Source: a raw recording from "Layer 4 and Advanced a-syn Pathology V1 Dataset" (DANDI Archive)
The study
Alpha-synuclein preformed fibrils, which seed Lewy-like aggregates, were injected into mouse primary visual cortex (V1), and neuronal calcium was later imaged there in vivo. The collection covers layer 4 (Scnn1a-Cre:GCaMP8s mice, 3-6 months after injection) and advanced pathology (Thy1-jRGECO1a mice, 11-13 months).

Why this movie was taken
It is one of many recordings, not chosen for what it shows. It is a spontaneous activity run in a live Thy1-jRGECO1a mouse, 12 months after injection; the file does not say whether this mouse got fibrils or was a control. Two-photon imaging shows jRGECO1a, a red calcium indicator in excitatory neurons that brightens when they fire; it does not label aggregates. Left: fluorescence at fixed contrast. Right: same field, dF/F above each pixel's 30th percentile, black 0% to white +35%; fine speckle is noise and embossed edges are tissue motion. The clip covers 59.6 s (150 frames, 0.4 s apart, each averaging 4 raw frames at 10 Hz), about a fifth of the run. Frames were rigidly aligned and smoothed in time and space; bleaching was not corrected. Scale is not recorded; the view may be rotated or mirrored.

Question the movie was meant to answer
What calcium activity, if any, occurs in this V1 field during a spontaneous run, and where and when?

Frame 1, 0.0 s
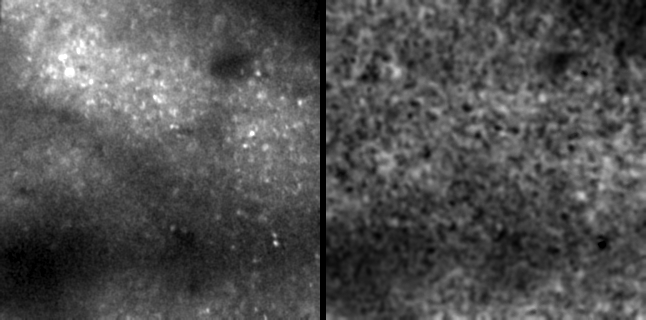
Excitatory neurons of mouse V1, with the dense mesh of dendrites and axons between them, carry the jRGECO1a signal here. When such a cell spikes, voltage-gated channels admit calcium, the indicator binds it and brightens within tens of milliseconds, then dims as pumps and buffers clear the calcium. In Thy1-jRGECO1a lines the half-decay is only about 0.11-0.18 s [PMC6181368], so at 0.4 s per smoothed frame a brief burst should last two or three frames, and anything longer implies continued spiking. With no stimulus being delivered, any activity would come from recurrent cortical circuits, thalamic input and the animal's arousal or movement. In other work, seeded alpha-synuclein pathology raises cortical activity in vivo [PMC8643497], but this mouse's treatment is unknown and jRGECO1a does not show aggregates.

At this moment the network looks quiet, with no cell or group clearly firing. Resting fluorescence comes from diffuse neuropil and many compact bright puncta, densest in one oblique band; these may be small somata, processes, autofluorescent lipofuscin or jRGECO1a stored in lysosomes, where it is bright but does not respond [PMC4846379, PMC6181368]. Brightness alone therefore does not mean activity, and the brightest puncta mostly fail to stand out in dF/F. The dark oval and broad dim zones are probably blood vessels or their shadows. A few small spots rise modestly above the speckle, and the neuropil sits about 10% above baseline, which could be weak shared activity or simply early, unbleached signal. Later frames must show whether either rises and decays like a calcium transient.

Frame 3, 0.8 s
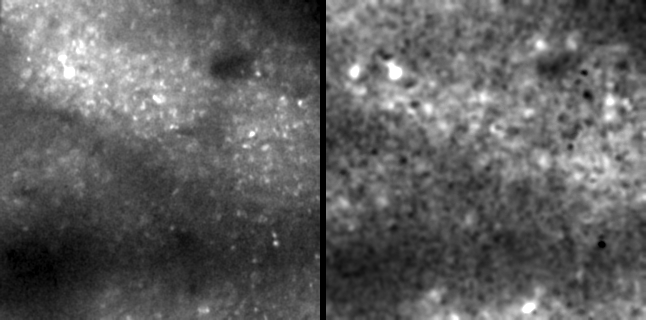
Several excitatory neurons, or their processes, have begun to fire, and a weaker rise in activity is spreading through the surrounding neuropil. By 0.4 s, jRGECO1a brightens sharply at a compact spot in the oblique band, with smaller rises at a neighbour beside it and a spot at the opposite edge of the field. All three persist or strengthen by 0.8 s, when fainter spots join along the band and near the dark oval, probably a vessel. This staggered recruitment suggests spikes in a few units within a broader swell of synaptic and axonal activity, perhaps driven by recurrent input or a change in arousal.

The strongest responder coincides with one of the brightest resting puncta, so contrary to my earlier note, at least that punctum is probably active rather than simply lipofuscin. Dark rims beside it suggest slight tissue movement, but the neighbour's rise over dimmer tissue is harder to explain that way. No decay is visible yet.

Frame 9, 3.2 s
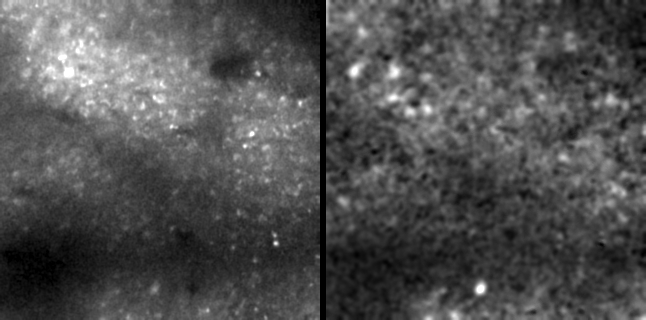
The network's shared swell has peaked and subsided, while individual excitatory units fire in turn rather than together. Neuropil jRGECO1a is strongest along the oblique band at 1.2-1.6 s, then falls until most of it is dimmer at 3.2 s than at 0.8 s. Because it rose first, bleaching alone cannot explain this. A brief wave of synaptic and axonal input, perhaps arousal-linked, fits, though dark spots beside bright puncta fade near 2.8 s, so tissue movement may contribute.

The decay missing earlier now appears. The first strong responder and the opposite-edge spot fade over about a second, as calcium clears. One unit below the oval rises at 1.6 s and is gone by 2.8 s; another, in the dim zone, fires more briefly. Near the opposite edge, a dim, compact unit lights up at 2.4 s and stays bright after the neuropil has fallen, probably through repeated spiking. The first responder's neighbour also stays elevated, while the responder itself returns weakly at 3.2 s, through renewed firing or movement.

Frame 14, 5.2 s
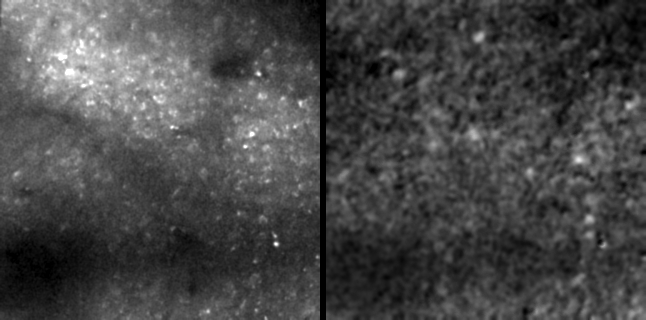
Activity passes from one small set of excitatory units to another while the shared neuropil signal ebbs again. In the oblique band, two neighbouring puncta strengthen together at 3.6 s, stay bright at 4.0 s, then fade by 4.8 s. Their matched timing suggests linked cells or, probably, two swellings of one active neurite. The sustained unit near the opposite edge finally dims at 3.6 s and disappears by 4.0 s, as expected once spiking stops and calcium is cleared.

The dim-zone unit that fired briefly at about 1.6 s now fires again, rising at 3.6 s and peaking at 4.0-4.4 s in the same place. Two separate transients at one site, with a return to baseline between them, are good evidence for spiking. A new unit at the band's lower margin follows at 4.4-4.8 s; both then fade. Diffuse jRGECO1a signal lingers until about 4.4 s, then drops, most clearly in the band, suggesting that shared synaptic and axonal drive is weakening. Weak spots near the bright pair persist at 5.2 s. Dark patches beside the brightest puncta make their late signals, including the first responder's weak return, more likely tissue movement than renewed firing.

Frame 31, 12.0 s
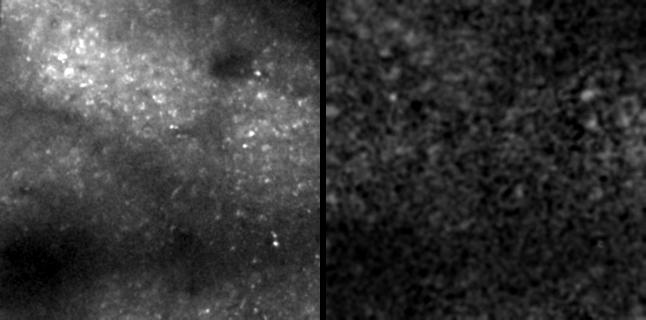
The network produces two further surges, one field-wide and one local, then falls to its quietest state so far. At 7.2 s jRGECO1a rises through most of the neuropil, and by 7.6 s a broader patch between the oblique band and the punctate cluster below the oval stands out most strongly, leaving only a faint residue at 8.8 s. Such a spread suggests shared synaptic and axonal drive, perhaps arousal-linked, though dark streaks beside bright puncta show that movement contributes.

The second surge is focal. One compact unit in the cluster beside the oval, only weakly elevated at 9.6 s, brightens at 10.0 s and peaks at 10.4 s with another at the nearby field edge, within a halo of raised neuropil, while distant tissue changes less. The tissue does not change plane as it rises, so this is probably a spike burst with local recurrent input or overlapping neurites. As it fades, a second cluster unit farther from the oval takes over at 11.2-11.6 s, so firing passes between neighbours. By 12.0 s all have largely cleared their calcium. The small spot left nearby is a separate neighbour, already faintly active at 8.8-9.6 s. Bleaching cannot explain these rises and falls, but may deepen the final low.

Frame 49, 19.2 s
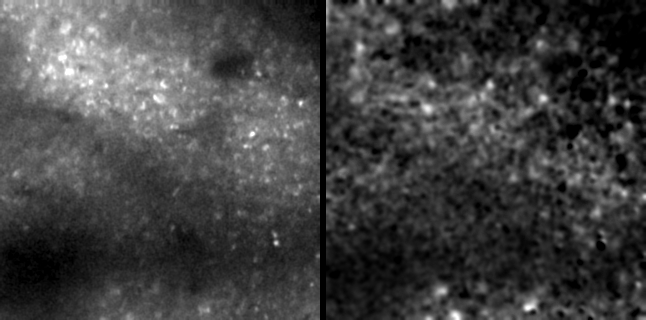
The excitatory network passes through two modest activity phases, but by 19.2 s tissue movement probably accounts for much of the apparent surge. At 13.2 s the neuropil signal rises mainly in the dimmer tissue beyond the oblique band. By 14.4 s it is concentrated at the band's margin, while the small neighbour beside the oval stays active. A compact unit at the cluster's inner edge fires alone at 14.8-15.2 s as the neuropil ebbs, and all are gone by 15.6 s, consistent with brief shared input followed by calcium clearance.

At 16.8 s two compact units in the band brighten. One fades at once; the other strengthens and stays bright to about 19 s, while several different band units light up at 17.2-17.6 s and then largely subside.

The brain begins to shift in depth at about 17.2 s and is farthest out at 19.2 s, which rigid alignment cannot undo. The bright punctum beside the oval and another at the band's lower edge fade by 19.2 s, leaving dark holes in dF/F around the oval, while larger rounded profiles, perhaps somata, appear in the band. The long-lasting unit's first rise slightly precedes the shift, so it probably spikes, but its persistence and the new spots there and at the far edge may be cells entering focus; a startle or locomotion could cause both movement and firing.

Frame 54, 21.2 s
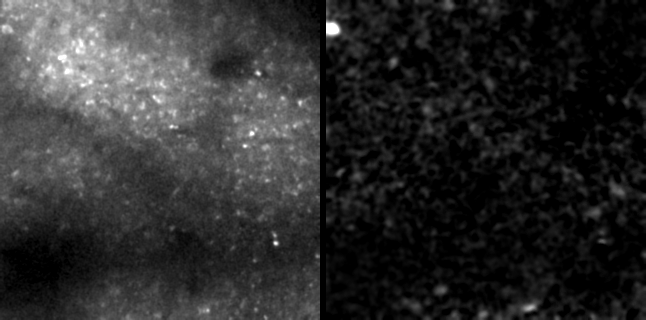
The excitatory network falls quiet except for one strongly firing unit, as the tissue settles back toward its earlier plane. At the oblique band's end, beside the field edge, jRGECO1a rises faintly in this unit at 20.0 s, clearly at 20.4 s, and stays intense through 21.2 s while almost everything else dims. A rounded profile emerges there in the fluorescence. Its sustained climb against the falling background suggests repeated spiking in a soma, probably, rather than shared input.

The punctum beside the oval and the one at the band's lower edge return while the dark holes close, supporting the depth shift inferred earlier. Several spots in the band and near the opposite edge glow around 19.6-20.4 s and then fade; because they vanish as focus recovers, firing and out-of-plane cells cannot be separated. The neuropil falls steadily in every region from 20.4 s, losing about 6% by 21.2 s. Since jRGECO1a in these mice decays in well under half a second, a decline spread over successive frames suggests that synaptic and axonal drive is winding down gradually, with refocusing adding to the change.

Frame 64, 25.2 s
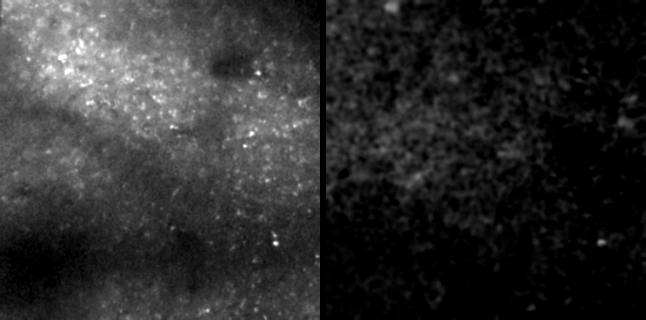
The network drops into its deepest lull so far, then a field-wide wave of activity restarts it. The soma-like unit at the band's end stops firing: its jRGECO1a signal falls sharply by 22.0 s and is almost gone at 22.4 s, as calcium is cleared. Another compact unit inside the band peaks at 22.0 s, dims at 22.4 s and vanishes by 23.2 s, so single-cell spiking outlasts the shared signal.

From 22.4 to 24.8 s all the neuropil sits 4-14% below baseline, deepest in the punctate cluster and the tissue above the oval, suggesting sparse synaptic and axonal activity, perhaps a cortical down-state. The puncta stay sharp and in place, so focus change is not the main cause. Between 24.8 and 25.2 s the signal climbs by about 8-11% in the band, the dimmer tissue and the cluster alike, and by less in the far dim zone. The band and dimmer tissue cross baseline first only because their low was shallower. This common onset, which bleaching cannot produce, probably reflects returning shared cortical or thalamic drive. The persistent spot in the bright pair near the opposite edge is more likely movement than firing.

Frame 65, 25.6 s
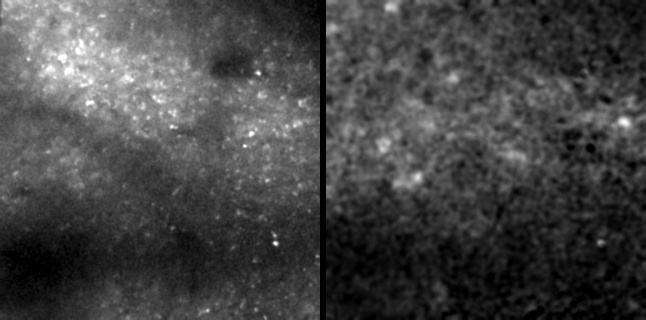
The wave that ended the lull now becomes a strong field-wide activation, with single excitatory units firing on top of it. Within 0.4 s neuropil jRGECO1a gains a further 7-10% almost everywhere, most in the dimmer tissue beside the band and including the cluster and far dim zone, which the damped dF/F makes look weaker than it is. That fast, broad onset suggests synchronous synaptic and axonal input, perhaps a cortical up-state or arousal. The dark oval brightens too, although it holds few or no labelled processes, so part of this shared signal is out-of-focus light from tissue above and below.

Units faintly raised at 25.2 s, including one in the band, an elongated one at its lower margin and a close pair in the dimmer tissue, all strengthen in place, so local spiking probably builds with the shared drive. A rounded, slightly ring-like unit also emerges in the dimmer tissue, perhaps a soma with a dim, indicator-poor nucleus. Another brightens near the edge beyond the oval, but dark holes at bright puncta nearby mean movement may contribute there. The punctum in the bright pair weakens as the neuropil rises, supporting movement rather than firing.

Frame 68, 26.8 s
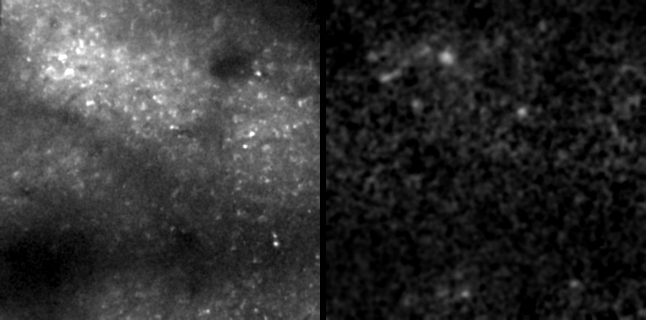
The field-wide activation peaks and collapses in about a second, while firing passes from the dimmer tissue to units in and beside the oblique band. At 26.0 s the ring-like probable soma, the close pair and the elongated unit are strong within raised neuropil; by 26.4 s all have faded, as has the unit at the edge beyond the oval. One compact unit at the band's inner end then peaks at 26.4 s and dims, while another at its lower margin spans 26.0-26.4 s, both consistent with brief spiking followed by calcium clearance.

By 26.8 s neuropil jRGECO1a has fallen about 8% from its peak and is near baseline almost everywhere, so shared synaptic and axonal drive has probably weakened sharply. The tissue holds its plane: puncta keep their places and sharpness, and rounded profiles stand out in the band mainly because the diffuse signal around them has dropped. One band unit stays bright through 26.4-26.8 s against this fall, so continued firing is likely there. Elongated signals over a rounded profile and faint far-edge spots are weaker and could be other neurites or late firing.

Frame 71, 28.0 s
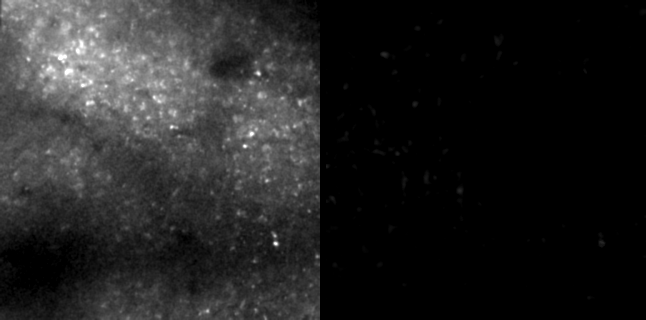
The excitatory network sinks below its usual baseline, though not as far as in the lull before 25 s, as the last individual units stop firing. The band unit that outlasted the collapse fades at 27.2 s and is lost by 27.6 s, as expected when spiking stops and calcium is cleared. The unit at the band's lower margin is gone even sooner.

Neuropil jRGECO1a falls progressively in every region, until by 28.0 s almost the whole field lies below its 30th percentile, some 15-18% under the 26.0 s peak in the band and about 20% under it in the cluster. That is too fast for bleaching. The tissue stays in the same plane, and the contrast of the static puncta changes by only a few per cent while the diffuse signal drops. A dilating vessel or a weaker laser should dim puncta and neuropil together, and blood-related changes in other V1 recordings average only about 1% [PMC12119086], so silent axons and synapses are the likeliest cause.

The elongated band signal breaks into spots that change place and then fade, which is too brief to assign to particular cells.

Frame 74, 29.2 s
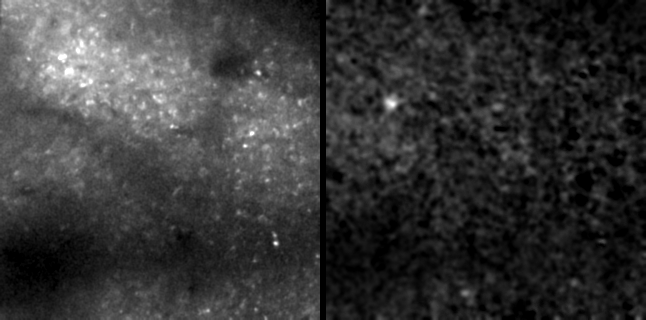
The excitatory network climbs out of this second lull, and one unit at the oblique band's margin begins firing strongly. Neuropil jRGECO1a edges up across most of the field at 28.4 s and jumps by several per cent everywhere at 28.8 s, crossing baseline first in the band's near end and the dimmer tissue. At 29.2 s it sits 1-8% above baseline, highest in the band's near end and least above the oval. This suggests that shared synaptic and axonal drive is returning, as at 25.2 s.

The margin unit is faint at 28.8 s and intense 0.4 s later, far above the neuropil, as expected of a spike burst. Its neighbour, at a bright resting punctum, rises by 28.8 s and is gone by 29.2 s, so movement may explain it. Dark holes reopen in the punctate cluster near the oval only at 29.2 s, after the neuropil has already risen, so the depth shift they mark follows the rebound rather than starting it. The shift does overlap the strong unit's brightest frames, so that unit could partly be a soma entering focus.

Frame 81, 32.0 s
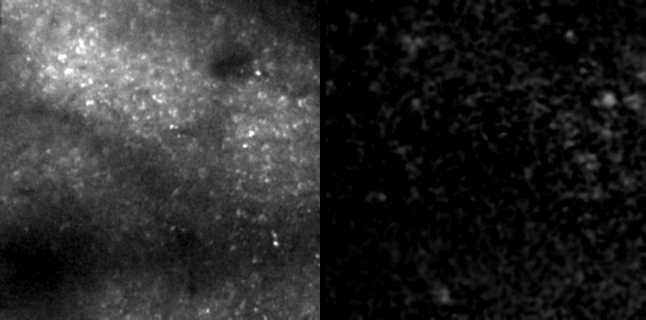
The network's recovery grows into a patchy, field-wide activation, then ebbs, lasting slightly longer in the punctate cluster below the oval. The band-margin unit stays intense through 30.0 s, dims at 30.4 s and is gone by 31.2 s, which fits a spike burst followed by calcium clearance. However, the dark holes near the oval close over the same period, so refocusing may contribute.

Firing passes to other units. A pair at the edge beyond the far dim zone and a unit beside the bright pair rise from 29.6 s and peak around 30.0-30.4 s. Units inside the band follow, ending with a close doublet at 31.2-31.6 s. Neuropil jRGECO1a climbs at 30.0 s around the cluster and most strongly at that far edge, then at 30.4 s above the band, while the band itself stays nearly level, suggesting shared synaptic input with local differences.

By 32.0 s most neuropil is back within about 1% of baseline, yet the cluster is still nearly 3% above it and one unit near its edge, bright since 31.6 s, persists. This suggests a little residual local drive, but the tissue is slipping out of plane again at 32.0 s, so the small difference could be focus.

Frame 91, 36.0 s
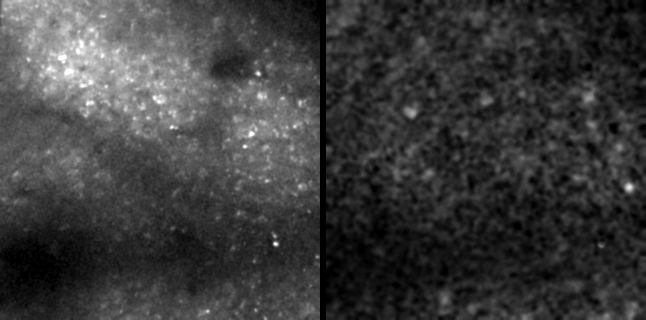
The excitatory network stays mostly silent for about three seconds, with one weak, failed recovery, then restarts broadly. The cluster below the oval loses its residual activity by 32.8 s, and nearly the whole field sits 6-10% below baseline at 33.2 s, deepest in the cluster and at the far edge. Neuropil jRGECO1a rises by about 8-12% in most regions to regain baseline at 34.0 s, but is gone again at 34.8 s. This stuttering suggests alternating low and high synaptic drive, perhaps tied to arousal; bleaching could deepen the lows but cannot produce the rebounds. After a brief slip at 32.4 s the tissue holds one plane from 33.2 s, so focus does not drive these swings.

By 36.0 s the neuropil rises across the field. A unit at the band's lower margin, faint at 34.0 and 35.2 s, strengthens with it, and one at the field edge beyond the cluster stands out most. That edge unit and another in the cluster match compact fluorescent profiles, and in steady focus local spiking is the best reading. The bright pair's small signal persists through the lull, again favouring movement there.

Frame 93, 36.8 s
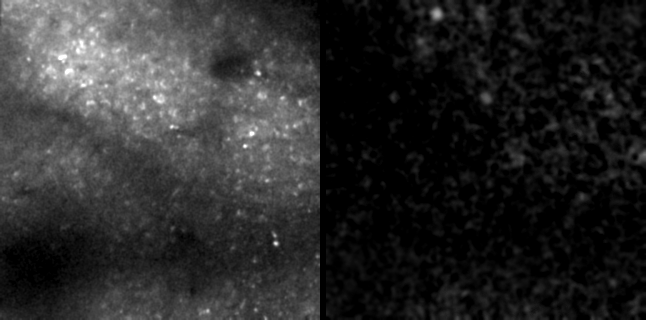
The restart fails almost at once: shared activity in the excitatory network collapses within 0.8 s while a few units fire on or start up. Neuropil jRGECO1a is already falling at 36.4 s, and by 36.8 s it is at or below baseline in the band and the dimmer tissue beside it, where it falls furthest. It survives better around them, by about 5% at the far edge, 3% in the far dim zone and above the band, and 2% in the punctate cluster. The band and its neighbour therefore lose their drive first; the cluster is not specially spared.

Individual units do not follow the neuropil together. The unit at the band's lower margin is lost by 36.4 s, and the edge unit beyond the cluster fades by then and is gone by 36.8 s, so their firing was probably brief. A unit inside the band, on a compact bright profile, instead peaks at 36.4 s against the falling background and then dims, which favours spiking. Another, at the field edge beyond the band, appears at 36.4 s and persists. Some band puncta soften by 36.8 s, so a slight depth shift may add to the band's early loss.

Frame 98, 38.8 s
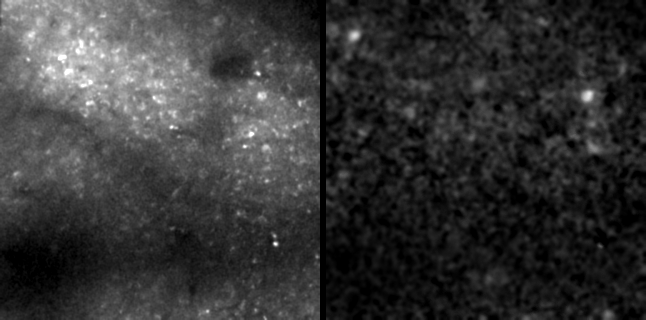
The excitatory network sinks further, then restarts with weak, broad activity topped by strong firing in a few units. Neuropil jRGECO1a is lowest at 37.2-37.6 s, though the edge beyond the punctate cluster keeps a faint residue. It returns within 0.4 s at 38.0 s and by 38.4 s is raised by about 4-5% through the band, dimmer tissue and cluster and by 7% at the far edge, as expected if shared synaptic drive resumes.

During the low, the edge unit beyond the band fades, while a diffuse spot in the band and a compact unit below the cluster glow briefly. After the rebound, a unit at the band's end brightens sharply at 38.4 s and persists. Within the cluster, a compact unit flares at 38.8 s with a weaker neighbour; both match rounded fluorescent profiles, probably spiking somata.

The band unit that peaked at 36.4 s is back at its own baseline by 37.2 s and shows only as a gap once the tissue around it rises, as expected after a brief burst. From 37.2 s the puncta stay sharp and fixed in place, so neither the rebound nor these units need a focus shift to explain them.

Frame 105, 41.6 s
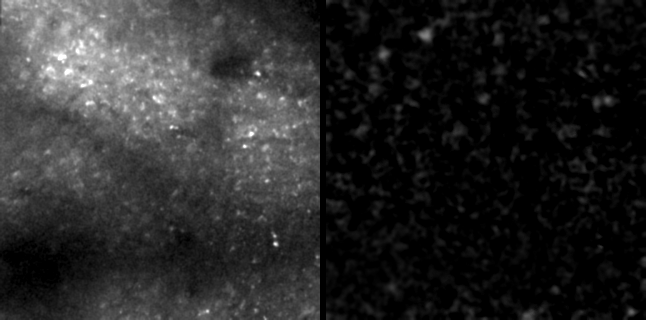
Firing in the excitatory network shifts into the punctate cluster below the oval and out to the field edge beyond it, before the whole network falls quiet. The cluster's compact unit stays intense through 39.2 s, weakens by 39.6 s and is gone by 40.0 s, consistent with a short burst followed by calcium clearance. Its neighbours rise at 39.2-39.6 s, and several edge units peak around 39.6-40.0 s within raised neuropil. One of these, at the edge beyond the cluster, is the unit that fired at 36.0 s, and a repeat at the same site favours a spiking cell. The tissue holds its plane throughout, so this order suggests genuinely staggered local recruitment rather than cells sweeping through focus.

Elsewhere, the unit at the band's end is already lost by 39.2 s, and one at its lower margin peaks at 39.6 s, then fades. A unit at the corner beyond the cluster lasts longest, peaking at 40.4 s and still fading at 41.2 s.

Neuropil jRGECO1a lingers about 3% above baseline to 41.2 s in the cluster, above the oval and at the far edge, after the band has returned to baseline. By 41.6 s nearly everything is at or near baseline, apart from weak spots in the band and cluster.

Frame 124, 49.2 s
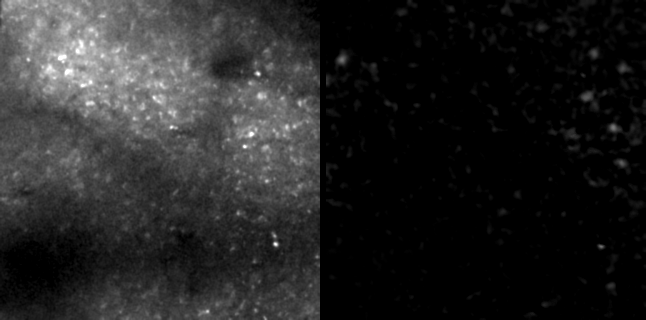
The excitatory network fails once to restart, then produces a broad, shifting activation before another low in which only a few cluster units keep firing. At 42.4-42.8 s neuropil jRGECO1a rises weakly in the band and the dimmer tissue beside it, with one stronger band unit, but by 44.0 s little remains except a faint regional residue and an isolated unit in dim tissue.

Activity returns at 45.2 s, when two edge units that also fired at 39.6-40.0 s light up again, and by 45.6 s it is strongest, near 5%, in the cluster and along the far edge, while the band is silent. At 46.8 s it favours the band's near end and the dimmer tissue; by 48.0 s the band is silent again and a residue of 2-3% remains mainly in the dimmer tissue and the far dim zone. The puncta stay sharp and fixed in place from 41.6 to 49.2 s, so this turnover suggests shifting synaptic drive rather than tissue tilt.

One cluster unit on a compact profile stays raised from 45.6 to 49.2 s as the neuropil falls, probably a repeatedly spiking soma. Other cluster units brighten by 49.2 s. Bleaching may deepen the final low but cannot explain these individual rises.

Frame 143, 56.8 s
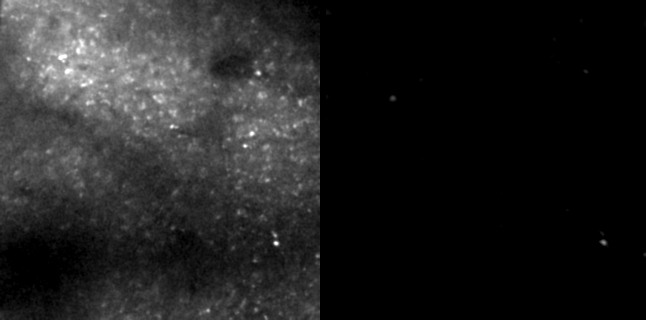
The excitatory network restarts, and its shared activity moves across the field before collapsing into a low as deep as that near 24 s. Two units at the edge near the oval peak at 50.0-50.4 s, having begun to rise while the tissue is still in plane. At 50.4 s neuropil jRGECO1a is raised beyond the oblique band and around the oval by 4-6%; by 51.6 s it favours the band and the punctate cluster; at 53.2 s most of the field is raised, most strongly, by 7%, in the tissue between the cluster and the far edge; and by 54.8 s only the far edge stays clearly raised. This slow drift suggests shifting synaptic drive, but the tissue leaves its plane from 50.4 to about 53 s, so progressive tilt could mimic it.

A compact unit at the band's lower margin far outshines the neuropil at 52.8 s and is gone by 54.4 s. It is the unit that shone at 16.8-19 s, also during a depth shift, so a burst and a cell entering focus both remain possible. Another, below the bright pair, is strong from 53.6 to 54.8 s and still faintly visible at 55.6 s after the neuropil has collapsed, so it probably kept spiking late.

The neuropil falls by about 9% between 54.8 and 56.0 s with the tissue back in plane, so depth does not explain the collapse. At 56.8 s a weak band spot, unchanged since 55.6 s, and the bright pair remain; the pair again suggests movement. Bleaching may deepen this low.

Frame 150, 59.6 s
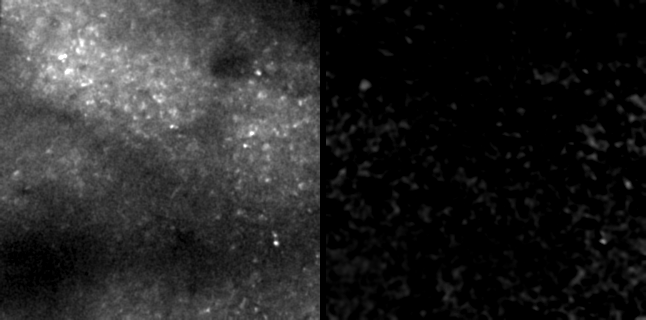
The excitatory network stays silent to about 57.6 s, then makes one restart that is already fading as the clip ends. Neuropil jRGECO1a climbs in every region from 57.6 s, crosses baseline first in the dimmer tissue beside the oblique band and around the oval, and peaks at 58.8 s, when the field has gained about 9% over its low. The cluster gains most, about 13%, because it had sunk furthest. By 59.6 s the band is 3-4% below baseline again, apart from one unit, and the signal remains mainly in the dimmer tissue, the cluster's outer side and beyond the bright pair. The rebound suggests moderate synaptic drive; it looks faint above baseline mainly because bleaching and the preceding low leave late values small.

A compact unit at the edge between the cluster and the bright pair is faint at 58.4 s, strong at 58.8-59.2 s and fading by 59.6 s. It also fired at 36.0 and 39.6 s, so this is probably another brief burst of one cell. A cluster unit near the oval peaks at 58.8 s, and one at the band's margin appears at 59.2 s and persists. The bright pair weakens as the neuropil rises, again favouring movement. The tissue is slightly off its earlier plane, but it was already there at 57.2 s and changes little until after 59.2 s, so a depth shift does not explain the restart.

